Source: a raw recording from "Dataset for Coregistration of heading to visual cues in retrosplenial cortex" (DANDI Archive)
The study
The authors image calcium activity in the retrosplenial cortex of awake, head-fixed mice in an air-floated circular chamber with visual cues on its wall. A motor turns the chamber and the mouse walks along with the floor, so its heading relative to the cues changed while its head stays still. They ask how this region aligns the sense of heading with visual landmarks.

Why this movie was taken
It is one of many recordings across mice and cue conditions, not chosen for what it shows. Female mouse SKKS091 expresses GCaMP6s in excitatory neurons (Slc17a7-Cre); cell bodies and neuropil are imaged by two-photon through a cranial window, and brightness rises when a neuron fires. There is one grey panel, 1.82 µm per pixel (about 690 µm across). The clip covers 0 to 53.7 s in 180 frames, about 0.3 s apart, each averaging 3 raw frames, with 2x2 binning, light smoothing and fixed contrast. It is an excerpt of a longer recording. The chamber is still until 3.8 s, then turns at about 19 degrees/s from 3.9 s to the end; full turns are completed at 22.6 and 41.1 s. Whether the lights were on is not recorded. Motion and bleaching were not corrected.

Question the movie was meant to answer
Does the activity of individual neurons or neuropil vary with chamber rotation or with the mouse's heading, and if so, which ones and when?

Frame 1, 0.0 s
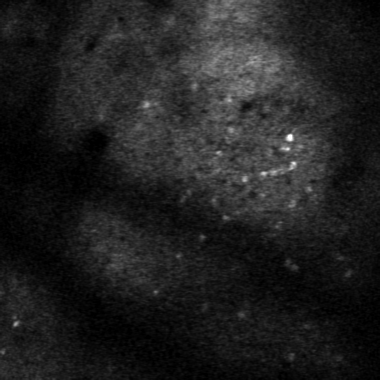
The excitatory neurons of this mouse's retrosplenial cortex carry GCaMP6s, which brightens when calcium enters as they spike; it rises over a few hundred milliseconds and decays over a second or so, so bursts show better than single spikes. From other work, this region receives heading signals from anterior thalamus and visual input from visual cortex, and some of its neurons fire for particular headings or landmarks. Turning the chamber will change heading while the head stays fixed, so vestibular signals are largely absent and visual cues, if lit, and walking must carry the information. A heading-tuned cell should fire once per turn, at the same angle; a cell driven by walking or arousal should follow movement instead.

The chamber is still now, and the tissue looks mostly quiet. Neuropil, the mesh of dendrites and axons, gives a diffuse glow, interrupted by broad dark bands that are probably the shadows of surface vessels. Few cell bodies stand out. One compact, soma-sized structure is very bright, and just below it a beaded process runs for roughly 60 µm, probably a dendrite or axon in the plane, with a dim soma-sized spot about 30 µm beyond its left end. One frame cannot separate active calcium from high resting expression, so their coming fluctuations will decide.

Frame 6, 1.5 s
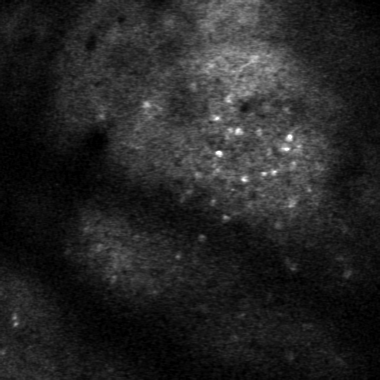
Several excitatory neurons fire while the chamber is still still, so this activity is not driven by rotation. Between about 0.6 and 1.2 s, three soma-sized spots left of the brightest structure rise from near neuropil level and stay bright, the third becoming clear last. A fourth, just beyond the left end of the beaded process, brightens only at 1.5 s. Fast rise with sustained signal fits GCaMP6s reporting spike bursts, and staggered onsets suggest loosely coordinated rather than synchronous firing. Neuropil around them brightens by about 10%, consistent with shared input, and a fine process, probably a dendrite or axon, emerges in the brighter neuropil above.

Meanwhile the beaded process fades to a few beads, probably calcium decaying after earlier activity. A small axial shift could also swap which processes are in focus. The brightest structure loses about a third of its signal by 1.2 s and partly recovers, so some of that signal is probably changing calcium rather than fixed resting brightness. These cells may be responding to arousal, movement or the current heading; only the coming turns can distinguish these.

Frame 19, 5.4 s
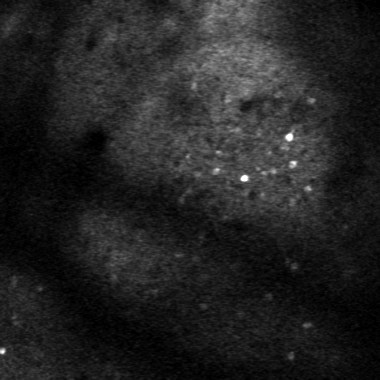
The set of active neurons changes as the chamber starts turning. The three cells that fired earlier, plus a neighbour that joined them around 2.1 s, fade over the second or so around and after onset and have lost about two thirds of their signal by 5.4 s, a decline about as slow as GCaMP6s decay. Other cells rise: one at the right end of the beaded process by 4.8 s, a weak one near the upper right edge of the main bright area by 5.1 s, then one below the process and another at the far left edge of the field by 5.4 s. The mouse has turned only about 30 degrees, so this handover could reflect heading tuning, but a response to the start of movement, or ongoing activity, fits equally well.

The cell just beyond the left end of the process was already very bright at 3.6 s, so rotation did not start its firing. The brightest structure dims near 2.7 s and then more than doubles by 5.4 s, so it is active. Neuropil shows no surge at onset, which gives little support to a strong, general arousal response. The return to this heading near 24 s will be the first test.

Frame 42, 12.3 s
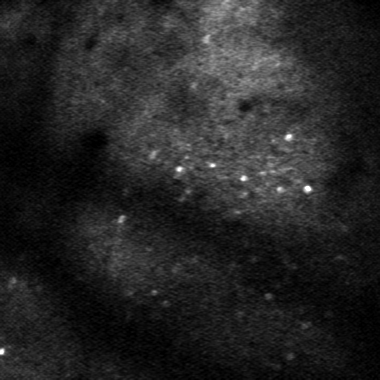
The active ensemble keeps changing during steady rotation, from about 30 to 160 degrees, which weakens steady walking alone as the explanation. The neuron below the right end of the process climbs to near-maximal signal by 6.6 s and holds it to about 11 s, over some 85 degrees, so it must keep firing; that fits broad tuning or sustained walking drive. Another cell appears by 8.1 s, near 80 degrees, fades by 11.1 s and partly returns. The cell beyond the process's left end stays near maximal until about 8 s, falls to a third by 11.7 s, then starts to recover at 12.3 s. The process fills from 6.3 s and is strongest near 10.5 s, possibly as calcium rises in a dendrite or axon.

Between 11.1 and 12.3 s the brain shifts by about 8 µm and returns, probably changing depth too: the process breaks up and a bright cell appears near the top. Neuropil brightens by about 15% in separate patches and stays bright at 12.3 s, once the tissue is back, so the several cells that stand out then probably share a movement-linked response as well as some refocusing. The brightest structure stays high throughout, arguing against narrow heading tuning.

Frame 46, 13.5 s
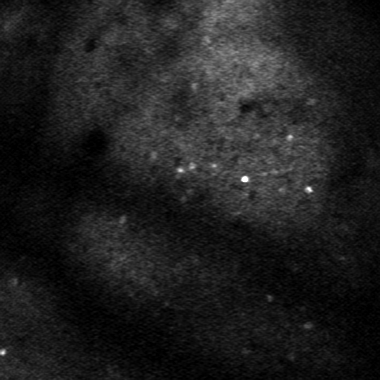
One neuron bursts while a shared, movement-linked response dies away. The cell beyond the left end of the beaded process jumps to near-maximal signal by 12.6 s and stays there through 13.5 s, about 165 to 185 degrees. It was also near maximal from the starting heading to about 80 degrees, so a single narrow preferred direction now fits poorly. In rats, some retrosplenial neurons fire at two opposite directions (PMC6055052), but firing unrelated to heading is as likely without repeats.

Neuropil falls by about 15% between 12.6 and 13.5 s in separate patches, and several cells that stood out at 12.3 s decline with it. Landmarks hold to about 1 µm and the fine tissue texture is stable, so calcium decaying after a shared burst explains this better than focus does. The brightest structure fades by about a third over the same second, which weakens my earlier argument that its sustained signal counted against heading tuning. One soma-sized spot at the left of the main bright area, silent until now, lights up at 12.6 s and remains on.

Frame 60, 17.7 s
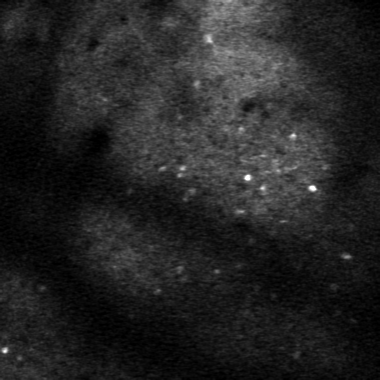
Two neurons beside the beaded process now dominate, and both act over too much of this first turn to suit a single narrow heading preference. The cell beyond its left end stays high from about 185 to 265 degrees, weakening by about a quarter, so it must keep firing. That also weakens the two-opposite-directions idea I raised for it. The cell below the right end dims by 14.1 s, then climbs back to near maximal by 17.1 s, a second active period within this turn. The spots at the left of the main area fade by 15.6 s, consistent with calcium decay.

The process nearly vanishes by 14.4 s, becomes a continuous line from 15.0 to 17.1 s, then breaks up. The brightest structure fades and partly recovers along with it while the tissue texture is stable, so shared calcium is likelier than focus; the process may belong to that cell or share its input. A neuron below it switches on by 16.2 s and stays visible. At 17.7 s many other spots emerge and neuropil brightens by about 10%, perhaps from shared input, but the tissue also starts to shift, by about 4 µm, so movement could have brought different cells into focus.

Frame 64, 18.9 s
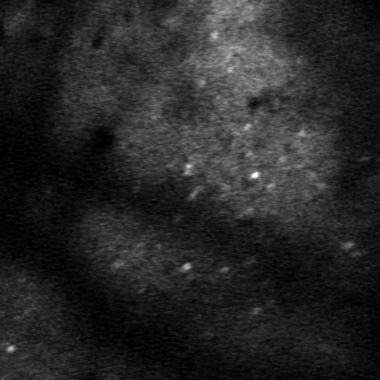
The brain moves in its window here, so much of the apparent change in the active ensemble is probably not firing. Tissue landmarks shift together by about 13 µm between 18.0 and 18.6 s, and cells smear at 18.3 s as they move during the scan. The mouse probably stepped or braced as it walked. The cell below the right end of the process falls from near maximal to almost neuropil level between 18.0 and 18.6 s, too fast for GCaMP6s decay, so it most likely left the focal plane. Its loss cannot mark the end of a preferred heading. The fine strands also fade. A cell near the top is bright, as it was during the movement near 12 s, which suits a structure that comes into focus whenever the brain shifts.

The cell beyond the process's left end is still very bright at 18.9 s, near 290 degrees, extending its long active period. A cell in the patch below the dark vessel band brightens from 18.0 s, and another appears farther down by 18.6 s; firing or refocusing could explain either. The many spots I noted at 17.7 s deserve the same caution.

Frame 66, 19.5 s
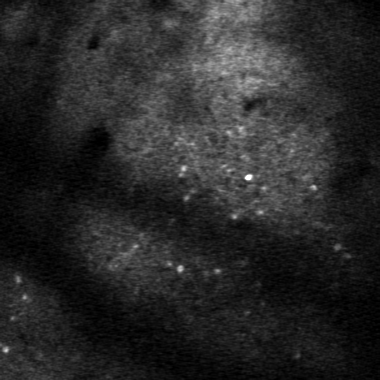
The brain moves most of the way back but probably settles at a different depth, so many of the newly visible cells result from refocusing rather than recruitment. Tissue landmarks return by about 8 µm, and cells that were stretched along one diagonal at 18.9 s become rounder, but the fine texture of neuropil and dark somata no longer matches that seen before 18 s. The brightest structure of the earlier plane has sunk almost to neuropil level.

Two short streaks bordering the vessel band resolve into pairs of spots, so they were at least partly smeared somata or process segments. Three small spots in the lower-left patch become distinct together by 19.2 s. A cell near the right edge of the main area also reappears, where the neuron below the process's right end was lost at 18.6 s, so it is probably not new. Others fade within about 0.6 s. Yet neuropil is now some 25% brighter than at 17.1 s across separate patches, so a movement-linked rise in activity is probably mixed in.

The cell beyond the process's left end strengthens to near maximal by 19.5 s, around 300 degrees. It probably continues firing, with sharper focus accounting for part of the gain. A fine strand also emerges in the patch below the vessel band.

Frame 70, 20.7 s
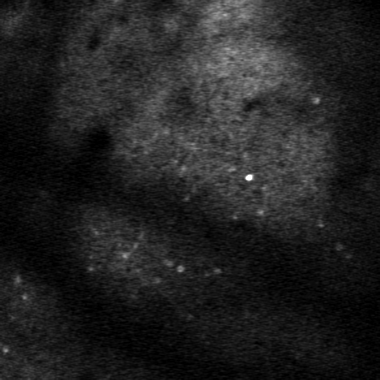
A shared, movement-linked response probably fades here, while the tissue is laterally steady to within 1 to 2 µm. Neuropil dims by about 15% in separate patches between 19.5 and 20.7 s, and many cells in the main bright area decline with it: the pair near the vessel band and the cell at the right edge fade stepwise. That pace suits GCaMP6s decay after a shared burst, so firing may have contributed more to their appearance than my last note allowed, though the fine tissue texture is still changing and slow axial drift remains possible.

One neuron at the upper right appears between 20.1 and 20.4 s, near 315 degrees, and stays on. A weaker spot stood there from 5.1 s to about 7 s, near 20 to 60 degrees. It may have begun firing again, but drift into its focal plane could also reveal it. In the patch below the vessel band, the strand sharpens and a spot at its lower end brightens by 20.4 s, perhaps a dendrite and its soma.

The cell beyond the beaded process's left end remains near maximal, now across roughly 160 degrees, favouring sustained drive over narrow heading tuning.

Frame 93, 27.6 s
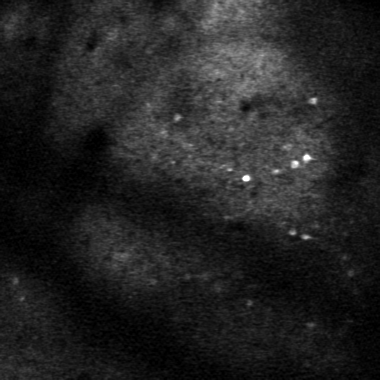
The mouse passes its starting heading at 22.6 s, giving the first repeat, and one neuron offers a candidate match. The cell at the beaded process's right end emerges by 21.9 s and is bright from 23.1 s, about 10 degrees into the second turn; a cell at the same place, within about 1 µm once local tissue drift is allowed for, rose near 15 degrees before. It is still on at 27.6 s, though, and two passes can match by chance. Another cell, near the vessel band, emerges by 23.1 s about 80 µm from the one that appeared near 30 degrees before, so it is not a repeat. The three cells active before rotation do not return, but the tissue now lies at a different depth, so that is no fair test.

The cell beyond the process's left end is near maximal here from 0 to 95 degrees, as it was from 0 to about 80 in the first turn. It holds that level at most other headings of this long active period too, so the match says little about tuning. The upper-right cell also stays on across some 140 degrees.

Further neurons join by 25.2 s. Several dim together at 26.4 s while neuropil dips by about 10%, then recover, so brief defocus is likely. Fading in the patch below the vessel band, with roughly 3 µm of drift, may also be focal.

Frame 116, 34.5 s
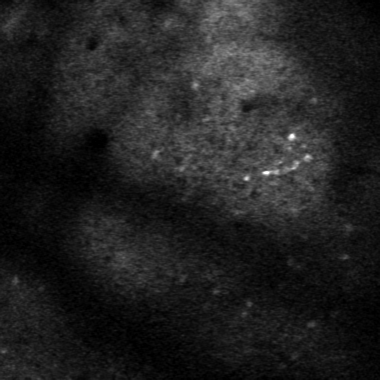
The visible ensemble turns over between about 30 and 34 s, roughly 140 to 220 degrees into the second turn, largely because the tissue drifts back in depth. The fine texture of neuropil and dark, probably unlabelled or silent somata regains its resemblance to the plane seen before 18 s, while vessel landmarks stay nearly still laterally. A cell above the process, at the place of the early brightest structure, emerges by 30.9 s and is very bright from 32.1 s. The process reappears at 32.1 s and is continuous by 33.3 s. Both were last seen before the depth changed, so their return to focus explains the timing better than heading does, although so strong a signal means their calcium is high. The upper-right cell and the pair by the vessel band fade meanwhile.

The cell beyond the process's left end stays near maximal until about 31.8 s, then falls by more than half by 34.5 s, near 230 degrees. It was near maximal at both depths earlier, so defocus is unlikely to explain all of this and its firing probably slackens. At these headings in the first turn it was near maximal, which further weakens simple heading tuning.

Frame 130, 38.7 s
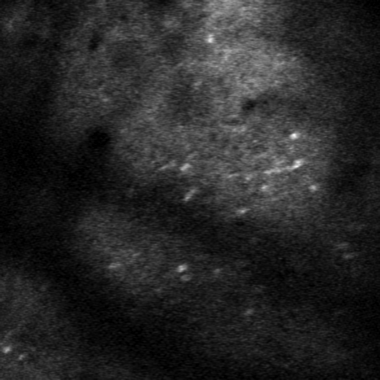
The tissue is back near the depth seen before 18 s, so the two turns can be compared fairly from about 235 to 270 degrees, and two neurons behave in opposite ways. The cell above the process stays near maximal from about 230 to 300 degrees, whereas the brightest structure at that place was dim over the shared headings in the first turn. The cell beyond the process's left end is dim now and was strongly active then. Neither fits a fixed heading preference. The process remains filled throughout, again together with the cell above it, which hints that it belongs to that cell or shares its input.

The neuron below the right end emerges by 36.0 s, near 260 degrees, and is bright by 37.2 s while vessel landmarks are fairly steady, so it probably fires. A cell there climbed near 235 to 255 degrees in the first turn, making this a candidate heading match, although it was also active earlier in that turn.

By 38.1 s the cell near the top and a pair below the vessel band appear. At 38.7 s somata stretch along a shared diagonal, with roughly 5 µm of displacement, and neuropil brightens. Similar motion began near 275 degrees before and near 310 now. If the mouse braces at similar phases of each turn, refocusing could mimic heading tuning.

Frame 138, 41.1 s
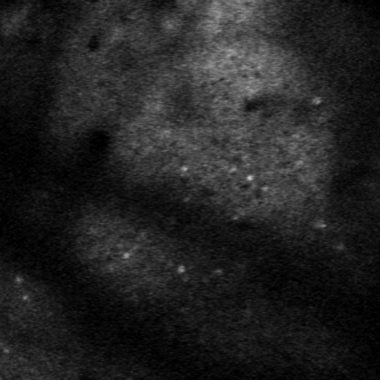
As the second turn ends (about 310 to 360 degrees), the brain makes a second large movement and settles at another depth, which probably explains much of the change in the visible ensemble. Landmarks shift together by about 14 µm between 38.4 and 39.6 s and come most of the way back by 41.1 s, and the fine tissue texture then resembles that seen after the first turn's movement. The cell above the beaded process stays bright until 39.6 s, then loses most of its signal by 40.2 s, so it more likely left focus than stopped firing. The process breaks into beads and fades, and the cell near the top fades by 40.5 s.

Meanwhile neuropil peaks near 40 s and then dims. One neuron beside the vessel band peaks at 39.6 to 40.2 s, and spots in the lower-left patch, a spot with a short strand below the band and finally an upper-right cell appear. The same constellation followed the first turn's movement, at headings some 30 to 45 degrees earlier, so emergence tied to movement or depth fits better than fixed heading tuning.

A cell at the long-active neuron's position sharpens at 40.2 s and holds to 41.1 s, at less than half its earlier peak. That neuron was near maximal at these headings before.

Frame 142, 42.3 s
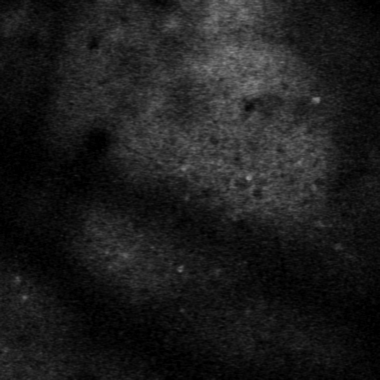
Most of the visible cells lose calcium signal together as the third turn begins (0 to about 23 degrees), and no new neuron clearly switches on. The two brightest cells in the main area, probably including the long-active neuron, weaken gradually, and much of the loss comes by 42.0 to 42.3 s. Neuropil dims with them by about 13% in separate patches, while landmarks hold to about 2 µm. Neuropil and cells faded together in the same way after the movements near 12 and 19 s, so a movement-linked response that decays at GCaMP6s pace is likely. Two dimmer neighbours are nearly lost within 0.3 s, too fast for decay, so they probably left focus.

The upper-right cell is the exception, staying bright through 42.3 s. It was also on past the start of the second turn, but its onset came about 45 degrees later this time. Both onsets followed a large brain movement by 1.5 to 2 s, which fits a change of depth or state better than heading. The onset near 15 degrees that I proposed as a repeat for the right-end cell is not evident on this third pass, which weakens that candidate, although its cell may be out of focus.

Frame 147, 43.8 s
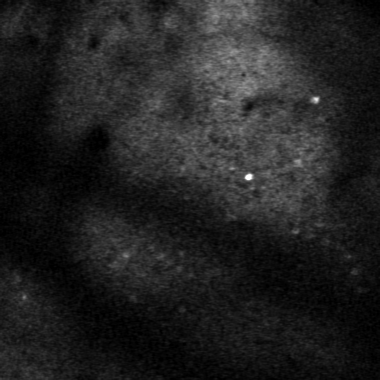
One excitatory neuron bursts, about 45 to 55 degrees into the third turn, while most of its neighbours stay quiet. This cell in the lower main area, at the long-active neuron's position, recovers slowly from 42.6 s. It then doubles to near maximal between 43.5 and 43.8 s, as expected when new spikes add calcium faster than GCaMP6s can decay. Vessel landmarks hold to within a few micrometres and neuropil changes by only a few per cent over that step, so firing explains the jump better than movement does. The neuron was near maximal at this heading in both earlier turns, but at 20 to 40 degrees it was near maximal then and dim on this pass, so its onset does not follow a fixed heading.

The upper-right cell also strengthens; it was on at this heading in the second turn too. A spot below the vessel band fades by 42.9 s, while faint spots emerge near the main area's right edge by 43.5 s, one at the place of the right-end cell of the second turn. A small dark profile sharpens then too, so slight axial drift may contribute to these weaker changes.

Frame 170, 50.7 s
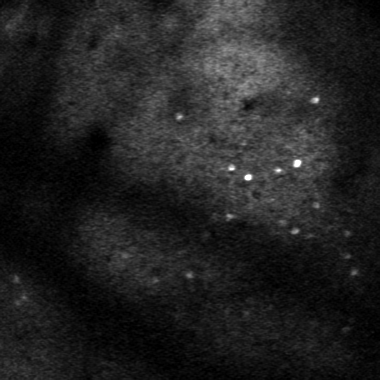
A second neuron joins the long-active one in sustained firing, and a small group follows near the end of the interval. This is the right-end cell of the second turn, about 90 µm away toward the main area's right edge: faint at 43.8 s, bright by 45.0 s (about 75 degrees) and near maximal from 46.2 to 50.7 s. In the second turn, at much the same depth, it was already bright at 10 degrees, so that onset does not repeat. Both neurons must keep spiking across roughly 100 degrees to hold GCaMP6s so high, and the upper-right cell also stays on, which suits sustained drive or very broad tuning. Another right-edge cell is more transient, peaking near 47.4 s and fading by 50.7 s.

Between 49.5 and 50.7 s (about 160 to 185 degrees), two neighbours strengthen, and a separate cell to their upper left appears. Landmarks barely shift, the tissue texture is stable and neuropil does not rise, so selective firing is likely. Cells at these places were visible from about 40 degrees in the second turn, so this is no repeat either, and the turnovers near 160 degrees in earlier turns came with brain movement or depth drift.

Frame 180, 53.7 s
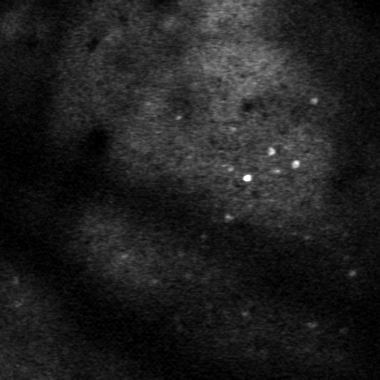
One neuron switches on in the third turn while several neighbours wane. The cell, about 50 µm from the right-edge neuron, emerges at 51.6 s (near 205 degrees), is bright by 51.9 s and stays so through 53.7 s (near 245 degrees). Vessel landmarks hold to about 2 µm and neuropil barely changes, so selective firing is likely. A cell at its place was active, less brightly, before rotation began; if it is the same one, it is not tied to a single heading. A dimmer cell to its upper left is visible from about 51.9 s and fades by 53.7 s.

The long-active neuron remains near maximal, now across roughly 190 degrees. Its left neighbour, the right-edge neuron and the upper-right cell weaken over one to three seconds, as expected when GCaMP6s decays after spiking slackens, though axial drift could add to this.

The beaded process does not visibly fill near 205 to 215 degrees, but the tissue is not at the depth where it was seen, so its absence is no test. The clip ends before the 255-degree candidate can be retested. No neuron shows a secure heading-locked repeat; more turns at one controlled depth are needed.

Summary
Retrosplenial excitatory neurons combine heading, visual and movement signals. Here GCaMP6s shows a sparse, changing set of active cells. With the chamber still, three neurons brighten between 0.6 and 1.2 s and a fourth by 1.5 s, so firing does not require rotation. Three of these fade around rotation onset as others rise by 5.4 s. The fourth, beyond the left end of a beaded process, is near maximal from 3.6 to about 8 s, from 12.6 to 31.8 s with modest dips, and from 43.8 to 53.7 s, and low between. Holding calcium that high implies continued spiking. The brain moves by 8 to 14 µm near 11.4, 18.6 and 39.6 s. After the last two it settles at a second depth, drifting back to the first between about 28 and 36 s, so whole sets of cells leave and return. Neuropil in separate patches brightens by about 15 to 30% around each movement and fades within about 2 s, probably a movement- or arousal-linked response.

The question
Partly. Individual neurons vary during rotation (13.5, 43.8, 51.9 s), and neuropil varies with brain movement, but neither follows heading here. The movements peak near 145, 280 and 330 degrees, and neuropil shows no surge at rotation onset. The long-active neuron differs at the same headings: strongly active at 235 to 270 degrees in turn one and dim in turn two, at the same depth; near maximal at 20 to 40 degrees in turns one and two and dim in turn three. The brightest early structure reverses the other way at 235 to 270 degrees. The right-end cell starts near 15 and 10 degrees, then near 75. Active sets at matched headings are no more alike than at other offsets. Only the 255-degree candidate is left untested on a third pass. A tuned minority could be missed with under three turns, two depths and unknown lighting.

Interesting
1. The same constellation of cells returns at 20.7 and 41.1 s, after similar movements, although headings differ by roughly 40 degrees. The fine tissue texture returns too, so recurring posture probably shifts the focal plane; fairly confident. Another recording from this mouse and one from a different mouse show no comparable jumps. Add an activity-independent red label, a depth stack, and posture and walking records.

2. One neuron stays near maximal for about 19 s, through a change of depth. This could be persistent firing, sustained walking or arousal drive, or abnormal calcium handling; the long elevation is clear, its cause is not. Compare unclipped traces with pupil and walking, check for nuclear GCaMP filling, and record its spikes.

3. The roughly 60 µm beaded process is seen only at the first depth. There it brightens and fades with the brightest structure above it, and is weakest when the long-active cell is strongest. It may be a dendrite or axon of the former, or share its input; low to moderate confidence. Trace its parent cell in a structural stack and image several depths quickly.

